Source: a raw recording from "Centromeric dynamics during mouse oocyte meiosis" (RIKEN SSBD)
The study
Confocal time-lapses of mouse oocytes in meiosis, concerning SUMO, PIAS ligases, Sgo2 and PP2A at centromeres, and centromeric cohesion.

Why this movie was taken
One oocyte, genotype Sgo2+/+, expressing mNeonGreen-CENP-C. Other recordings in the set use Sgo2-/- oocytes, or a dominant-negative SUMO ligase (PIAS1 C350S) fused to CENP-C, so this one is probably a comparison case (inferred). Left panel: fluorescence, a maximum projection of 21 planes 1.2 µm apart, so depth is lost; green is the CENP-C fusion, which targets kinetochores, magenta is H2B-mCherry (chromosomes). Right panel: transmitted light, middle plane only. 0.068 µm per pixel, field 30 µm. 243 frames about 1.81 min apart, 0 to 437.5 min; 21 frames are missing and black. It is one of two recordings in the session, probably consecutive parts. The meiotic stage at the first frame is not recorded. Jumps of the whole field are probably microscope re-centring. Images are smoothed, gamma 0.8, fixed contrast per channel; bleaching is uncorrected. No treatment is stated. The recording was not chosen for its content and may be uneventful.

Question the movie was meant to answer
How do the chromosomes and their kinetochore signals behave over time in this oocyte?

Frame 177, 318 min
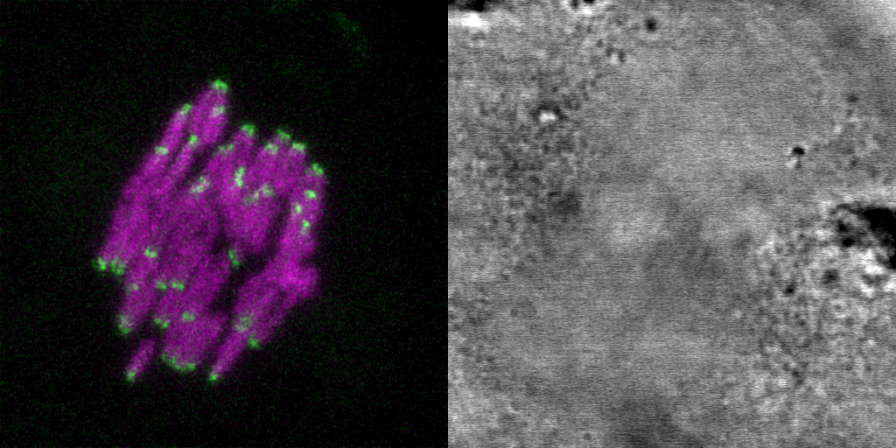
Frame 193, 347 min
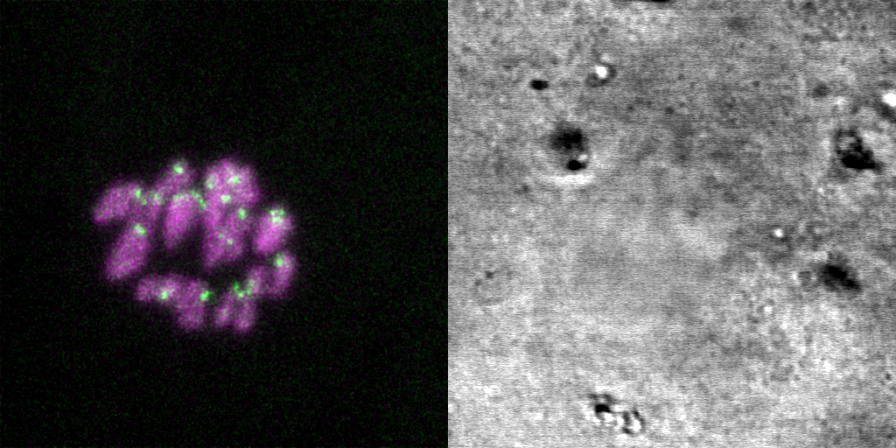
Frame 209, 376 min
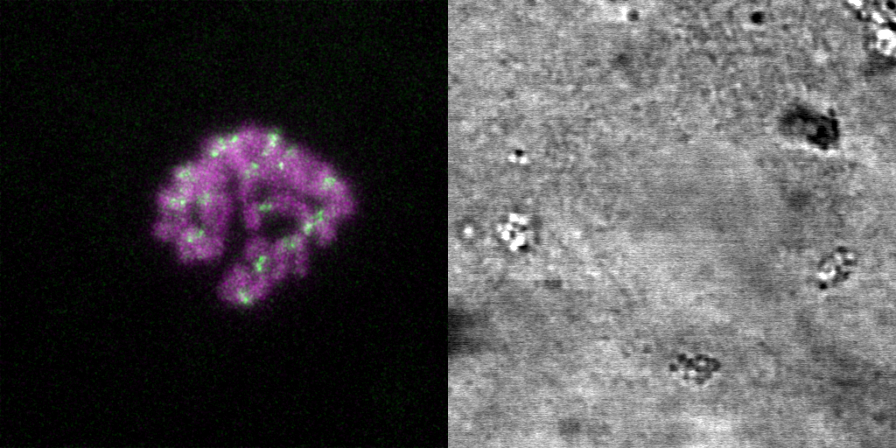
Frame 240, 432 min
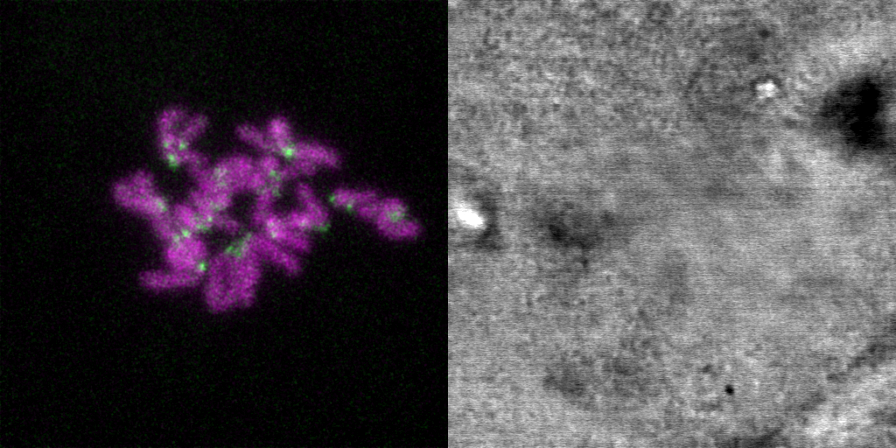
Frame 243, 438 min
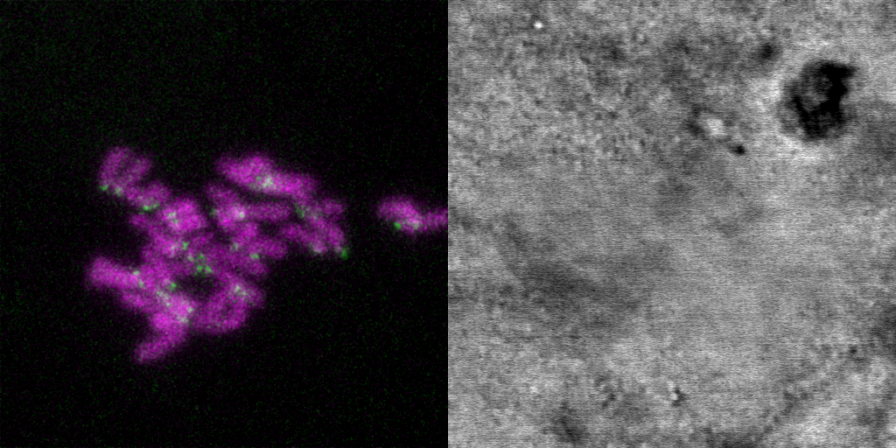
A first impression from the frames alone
Diffuse CENP-C signal seems to coat whole chromosomes from anaphase I to MII entry, then clear. Seen: up to 318 min CENP-C is confined to kinetochore spots and the arms show H2B almost alone. From about 324 min, clearly at 336-412 min, the arms look paler, as if a diffuse CENP-C-channel signal lies along the chromatin. By 432-438 min the arms look H2B-only again. My notes missed this. Contrast is fixed per channel and the change reverses, so bleaching alone does not explain it. Established: CENP-C binds nucleosomes and DNA, and CDK1 activity falls at anaphase I and rises again for MII. Inference: the fusion binds general chromatin weakly while CDK1 is low and is released when CDK1 returns. H2B bleed-through, a depth-dependent colour difference or overexpression are alternatives. The judgement is by eye from the display.

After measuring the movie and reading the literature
Tagged centromere protein briefly coats whole chromosomes between divisions
In mouse oocytes, an added fluorescent version of the centromere protein CENP-C spread along whole chromosomes around the first meiotic division and then came off: clearly in one normal oocyte, and less cleanly in the other three oocytes filmed through that division.

What cannot be shown comes first. No movie here manipulates or reports CDK1, and none has native CENP-C, free mNeonGreen or H2B alone. The cause is therefore untested, and only one wild-type oocyte with plain tagged CENP-C divides on film.

In that oocyte the observation is solid. The green channel marks only kinetochores late in meiosis I; as homologues part, the arms light up, and the retained chromosomes stay filled until they spread for meiosis II. Arm green relative to H2B goes from 0.097 ± 0.005 to 0.433 ± 0.010 and back to 0.20, still falling at the end. The rise begins within a frame or two of separation. At equal H2B brightness and more than 1 µm from any spot, green goes 7.3, 22.6, 33.2, then 15.3. That excludes bleed-through. Maximum projection, smoothing and crowding can add to the compact phase, but not make a threefold rise on spread anaphase arms. Kinetochore spots do not dim meanwhile. The first reader missed a weaker coat at the start of this film.

Other oocytes agree on the outline and disagree on the details. All three that divide gain arm green at or after anaphase I, and the two that go on to meiosis II lose it; two that stay in meiosis I show no jump. But in one PIAS1(dn)-CENP-C oocyte (L2) nothing rises at separation, and the coat appears at least ten minutes later, from about 11-15 to 33-39. The other (L3) starts high and is irregular, though its later loss is clear. In the Sgo2-/- oocyte (L1) the gain is mainly in the polar cluster, 16 to 40, and becomes inconsistent under stricter spot exclusion, so crowding contributes there.

The fusion thus associates reversibly with general chromatin in the gap between divisions: seen in these oocytes, inferred as binding. The first reader's explanation, falling and returning CDK1 activity, fits the main movie. The delayed rise in L2 fits a later phosphatase or Aurora step as well. The slow fading through meiosis I does not help: absolute arm green declines in four of six movies, is nearly flat in one and rises in one. Cohesin loss does not explain the loss of signal in MII.

The nearest known case is Repo-Man, held off chromosomes by CDK1 and Aurora B and loaded at anaphase (PMC4703885). What remains is that a tagged CENP-C does this between the two meiotic divisions and then leaves. I found no report; the likely source paper could not be read, and a study with mScarlet-CENP-C in mouse oocytes was seen only in passages. The CENP-C central domain did not cluster H3 arrays in vitro, so an exogenous-expression effect stays open. CDK1 or Aurora inhibition in metaphase I, and endogenous tagging, would decide.

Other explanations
H2B bleed-through: rejected for the main change by the matched-H2B test, <2%; a small constant bleed floor is possible and may explain the MI arm signal rising with H2B in L1.
Bleaching or display scaling: fixed contrast, reversible, <2%.
Depth or colour shift: spots stay constant while arms triple in main, about 3%.
Projection, crowding and kinetochore blur: cannot make the main rise, already present on spread anaphase arms more than 1 µm from spots, about 5% there; it may make a good part of the L1 polar excess and of the compact-phase height, perhaps 30% for those.
Cohesin loss: fits the main onset, not the early-MI coat nor the loss in MII, about 5%.
Sgo2 or PIAS/SUMO as the necessary switch: seen in 1 Sgo2-/- and 2 PIAS1(dn)-fusion oocytes, so not strictly required; effects on timing or strength cannot be judged from these numbers.
Aurora B/C leaving chromosomes, or phosphatase activation rather than CDK1 loss: open, about 30% together. The late rise in L2 suits a later step.
Overexpression or tag effect revealing a weak affinity: not excluded, about 50%; compatible with the main explanation.

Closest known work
Nearest: PMC4703885 (opened in passages): Repo-Man is kept off mitotic chromosomes by CDK1 and Aurora B; CDK1 inhibition targets it, and it loads in bulk in anaphase, half-maximal in 2-3 min, by dephosphorylation. Same: anaphase coating of whole chromosomes. Left as new: a tagged CENP-C doing so between MI and MII of oocytes, and coming off again for MII.
PMC8370769 (passages): PP2A-B55 reactivates at MI/MII in sea star oocytes; INCENP relocates. CENP-C is only a stain in the passages seen.
PMC8013787 (passages): mScarlet-CENP-C in mouse oocytes, GVBD to MII (Fig EV5); arm signal not mentioned in the passages; the figure may show it.
PMC10721191 (passages): Drosophila oocytes; CENP-C on general chromatin when CID is overexpressed.
PMC6883791 (passages): CENP-C central domain clustered CENP-A but not H3 arrays in vitro, which speaks against simple H3 binding.
PMC5839545 (passages): soluble non-centromeric CENP-C complexes in interphase nuclei.
Abstract only: PMC11879092, plant CENP-C DNA-binding regions; PMC6706241, Aurora B-CDK1 crosstalk in anaphase.

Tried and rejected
A first script printed nothing (probably timed out) and was replaced. A midzone-to-pole gradient in the main movie was dropped: with strict spot exclusion the relative difference existed before anaphase. The same gradient in L1 is real in pixels but confounded by crowding and inconsistent at 1.36 µm, so it is no longer used as evidence. "MI decline in all six movies reflects CDK1 rise", in my first version, is withdrawn after a check. "Starts at separation in every movie" is withdrawn after a check. Depletion of cytoplasm as the source was dropped: ring background falls in main and L1, rises in L3. Transfer from kinetochores was rejected. Totals in a maximum projection are not integrals and are not used.

